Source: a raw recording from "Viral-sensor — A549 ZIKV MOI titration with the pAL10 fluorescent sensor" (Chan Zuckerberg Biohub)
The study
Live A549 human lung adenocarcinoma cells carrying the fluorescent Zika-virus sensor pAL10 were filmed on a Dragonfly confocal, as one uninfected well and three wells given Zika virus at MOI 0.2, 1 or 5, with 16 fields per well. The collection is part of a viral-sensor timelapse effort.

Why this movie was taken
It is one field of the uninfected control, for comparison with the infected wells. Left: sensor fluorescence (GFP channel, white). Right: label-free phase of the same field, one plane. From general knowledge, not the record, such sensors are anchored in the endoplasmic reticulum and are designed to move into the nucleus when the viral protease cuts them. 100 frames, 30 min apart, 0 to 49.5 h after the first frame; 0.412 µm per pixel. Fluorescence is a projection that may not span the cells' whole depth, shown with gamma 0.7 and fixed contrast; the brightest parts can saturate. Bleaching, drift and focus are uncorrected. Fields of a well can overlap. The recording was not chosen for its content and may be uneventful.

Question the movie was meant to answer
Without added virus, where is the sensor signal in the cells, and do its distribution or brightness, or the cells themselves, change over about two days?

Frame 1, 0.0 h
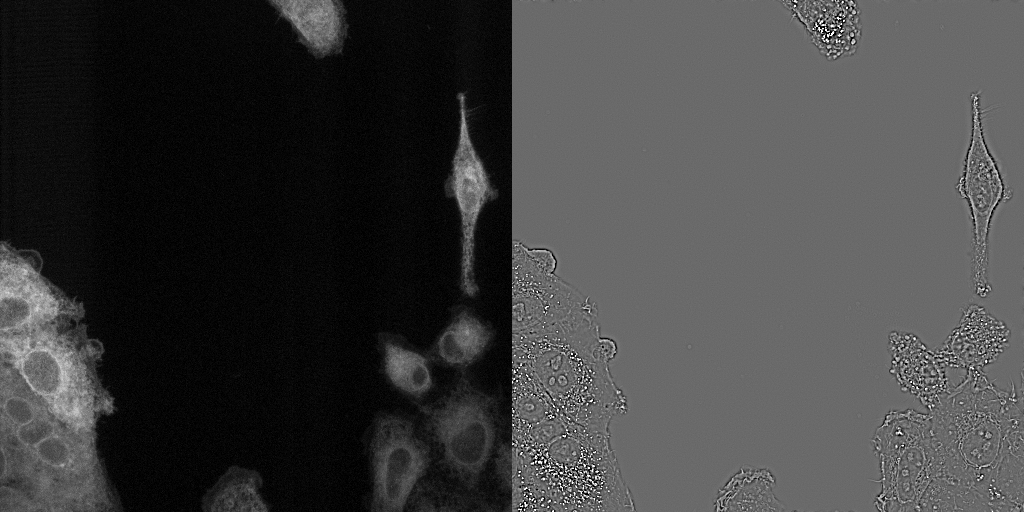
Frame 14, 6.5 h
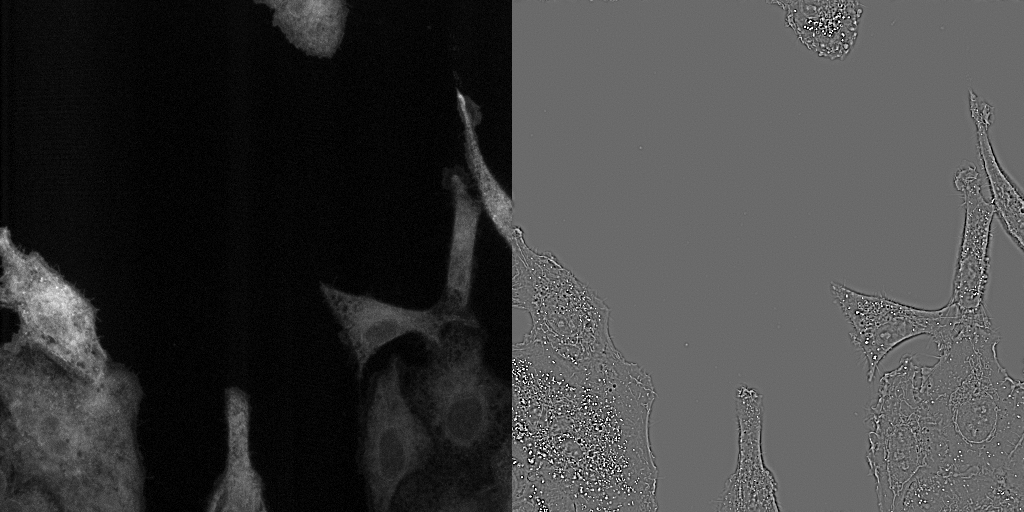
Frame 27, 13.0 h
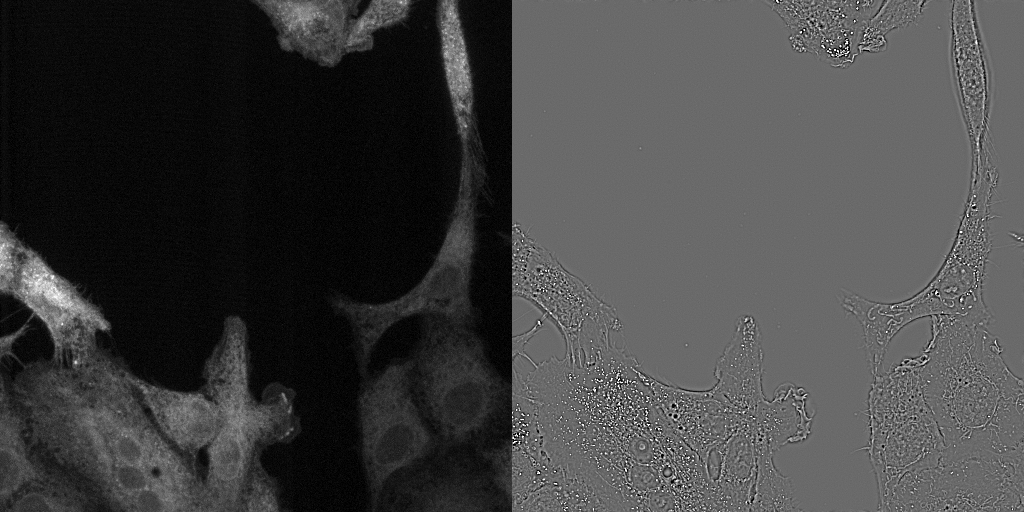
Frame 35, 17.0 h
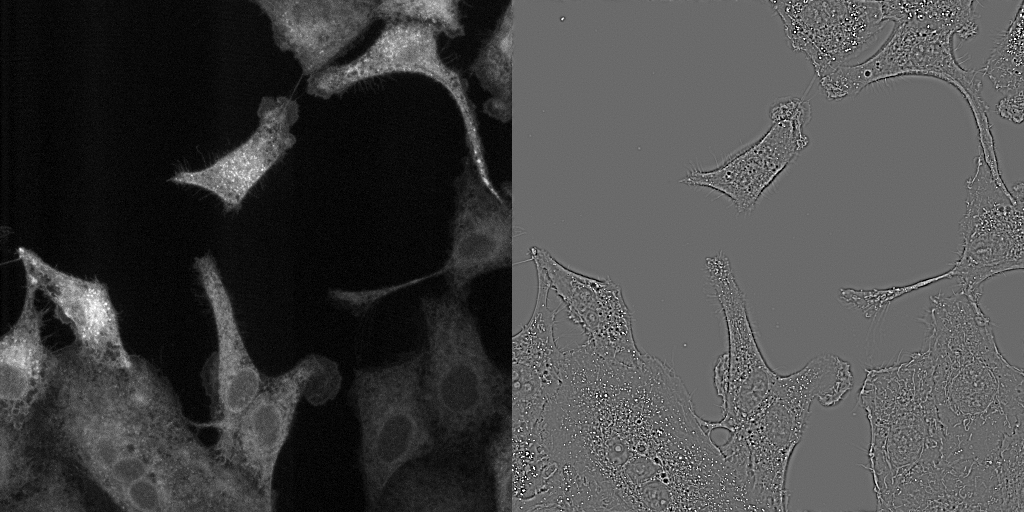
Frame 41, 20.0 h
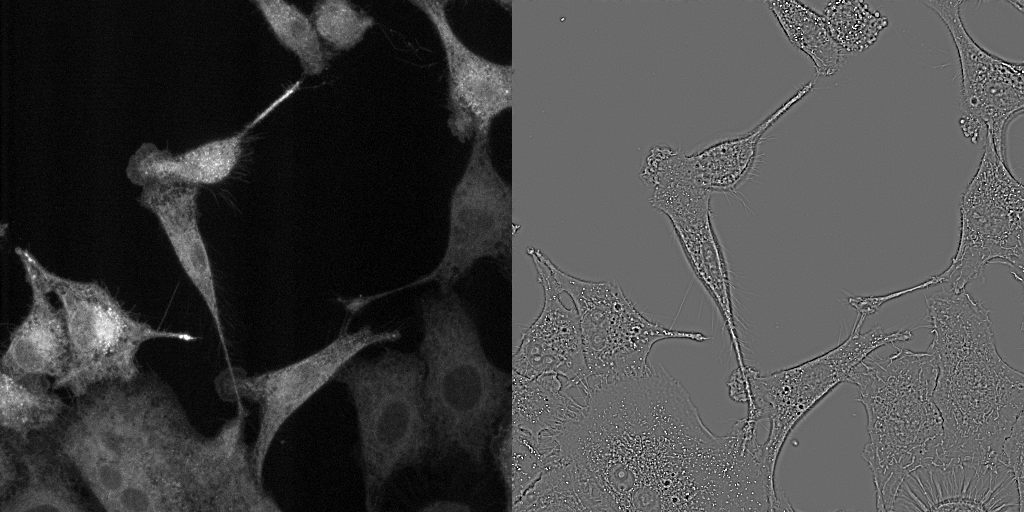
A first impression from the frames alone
An ER-type sensor also marks bleb rims and retraction fibres, hinting at a second, plasma-membrane or tubule-borne pool. Seen: at 0 h, rounded protrusions at the island edge have a thin fluorescent outline. At 9.5 h, dozens of fibres around the mitotic sphere carry sensor. At 22.5-26.5 h, thin, partly branched, beaded fibres remain fluorescent on the substrate after cell bodies withdraw. Established: retraction fibres and young blebs are mainly plasma membrane and actin, and usually contain little ER. Inference: some overexpressed sensor may reach the plasma membrane, some may be soluble, or fine ER tubules may be trapped in the fibres. Any of these would be a sensor pool that the ER-tether model does not describe, and the viral protease might not cut it. Some fibre beads could be migrasome-like, but they are not identified.

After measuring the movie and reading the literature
Virus sensor also lights cell edges and fibres
A fluorescent Zika sensor expected to sit on an inner cell membrane also lights some outer edges of lung cells and hair-like threads they leave behind; some of it may reach the cell surface, but these images cannot prove that.

The tests that would settle this cannot be run here: there is no ER marker, surface label or sensor-free cell. What follows is what is seen, then what is inferred.

Sensors of this class are described as tied to the endoplasmic reticulum until the viral protease frees them (general knowledge in the record). Most pAL10 signal fits that: reticular cytoplasm with rings round nuclei.

Seen: in frame 1, two of two protrusions profiled have a fluorescent outline, 120 and 135 at the rim against 56 and 85 inside. Two further intact-sensor edges have a slight dip or none, so clear rims are 2 of 4, both from one frame, and the protrusions may be ruffles rather than blebs. At 9.5 h the fan round one rounded cell fluoresces: peaks of 91-97 over troughs of 20-26. Later, branched fibres stay lit after cells withdraw and match phase in three boxes; the frame-20 box fails because cell bodies enter it. Only 1 of 5 hand traces in frame 51 is clearly positive on the stricter mean. By eye, edges or fibres are lit in 5 of 5 other movies, but automatic fibre signal was near zero in two of them.

Inferred: a minor share of anchored sensor at the plasma membrane, about 50% likely. A rim with a darker interior suggests membrane, and retraction fibres are mostly plasma membrane and actin. Against it, many cell borders are dark gaps rather than bright lines. Free GFP, folded ruffles and ER tubules remain open. Projection can turn a folded edge into a rim, but does not easily make fibres that match phase.

The infected wells did not decide it. Between cells with nuclear sensor, one fibre was nearly dark (3.6) and another was lit (16.1). Edge profiles and box correlations of such cells overlap those of intact-sensor cells. So whether this pool resists the protease, as the first reader suggested, is untested.

The nearest paper opened shows tagged emerin, and the isolated emerin and LAP2β segments, leaking from ER to the surface (PMC12393879). A related dengue sensor uses a transferrin-receptor segment. What is left as new is only that pAL10 lights some edges and fibres in these fields, not found in print in a limited search. It is a modest caution about where the sensor sits.

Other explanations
1. Soluble or cleaved GFP filling thin structures, about 20%. For: free GFP enters fibres, and boxes with nuclear-sensor cells still correlate (six of nine at 0.41-0.58 or 0.24-0.25 with rotated values up to 0.29). In other6 frame 40 a fibre between cells with nuclear signal is lit (16.1; 5-px mean 7.7, s.e. 1.4). Against: the dark interior of the two frame-1 protrusions.

2. Folding or thickness of ruffles brightening the edge, about 12% as the whole cause. For: phase shows many ruffles. Against: does not explain fibres.

3. Fine ER tubules in fibres and edges, about 13%. For: the sensor is mostly ER. Against: many evenly lit fibres round one rounded cell would be unusual for sparse ER. No ER marker.

4. Autofluorescence, scattered light or display, about 5%. Against: similar phase fibres differ widely in signal. One between cells with nuclear sensor (other6 frame 58, phase contrast 10.0) had 3.6, against 36.5 at contrast 7.0 in the main movie; one pair only. Parental cells are missing.

Projection and display: projection can add signal from different depths and make a folded edge look like a rim, and phase is one plane. It cannot easily make fibres that match phase. Gamma was inverted before measuring, but black-point clipping remains. Averaging along rays does not create the rim, which is visible in single frames. Excerpting is a risk: examples were chosen by eye.

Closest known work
Nearest, PMC12393879 (passages opened): tagged emerin leaks from ER/nuclear envelope to the plasma membrane and lysosome, and isolated emerin and LAP2β segments readily reach the surface. Same: an ER-type membrane fusion to GFP. Different: protein and cells, and surface-antibody proof. Left as new: only the rim and fibre signal of pAL10 in these fields.

PMC9640912 (passages opened): FlavER dengue reporter, GFP-NLS-cleavage site-transferrin-receptor segment, ER-localised until cleaved. Same class; passages read report no surface or fibre signal, and it may not be pAL10's design.

PMC12336820 (passages opened): same family; a reporter in ER tubules was not cleaved in dengue infection, so location affects cleavage. The passages read do not test a surface pool.

PMC5850402 (passages opened): A549 cells with an NS4B-NS5 GFP Zika reporter; uninfected signal called cytoplasmic, no nuclear translocation in mock. No edge pool in the passages read.

PMC11203561 (opened; searched words not found): ER-to-nucleus sensor for a coronavirus protease.

PMC9950420 and PMC11103717 (search openings only): migrasomes on retraction fibres; relevant only to the remnants.

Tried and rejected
Fibres go dark when the sensor is cleaved: not accepted. Automatic segments: intact main median 4.1 (43% above 5) against other6 1.9 (0%) (Mann-Whitney p = 0.009, inflated by repeated fibres) and other9 1.5 (12%), but intact other2 (-0.2) and other7 (0.2) are lower than the infected fields. other6 frame 40 is also lit.

Rims vanish after cleavage: not accepted. Edges of nuclear-sensor cells: other9 frame 100 is flat (50-52 edge, 45-49 inside); other6 frame 58 has a rim-like 47 falling to 31, s.e. up to 6.9; and intact other2 frame 1 has no rim.

Movie-wide detector: a check gave no output; a check gave positive excess in every movie and epoch (3.1-30.2), but picked cell edges and used a local maximum, so it separates nothing.

Box excess: the shifted-skeleton null equalled or exceeded the excess in several boxes (main frame 20: 48.7 against 50.1; other7: 17.5 against 24.8), as cell bodies entered. Box correlation did not separate cell states.

Hand traces: many slid onto cell edges, several with negative 5-px means (0 of 3 positive beyond error in main frame 20, 0 of 3 in other8 frame 100).

Migrasome identity: not testable.

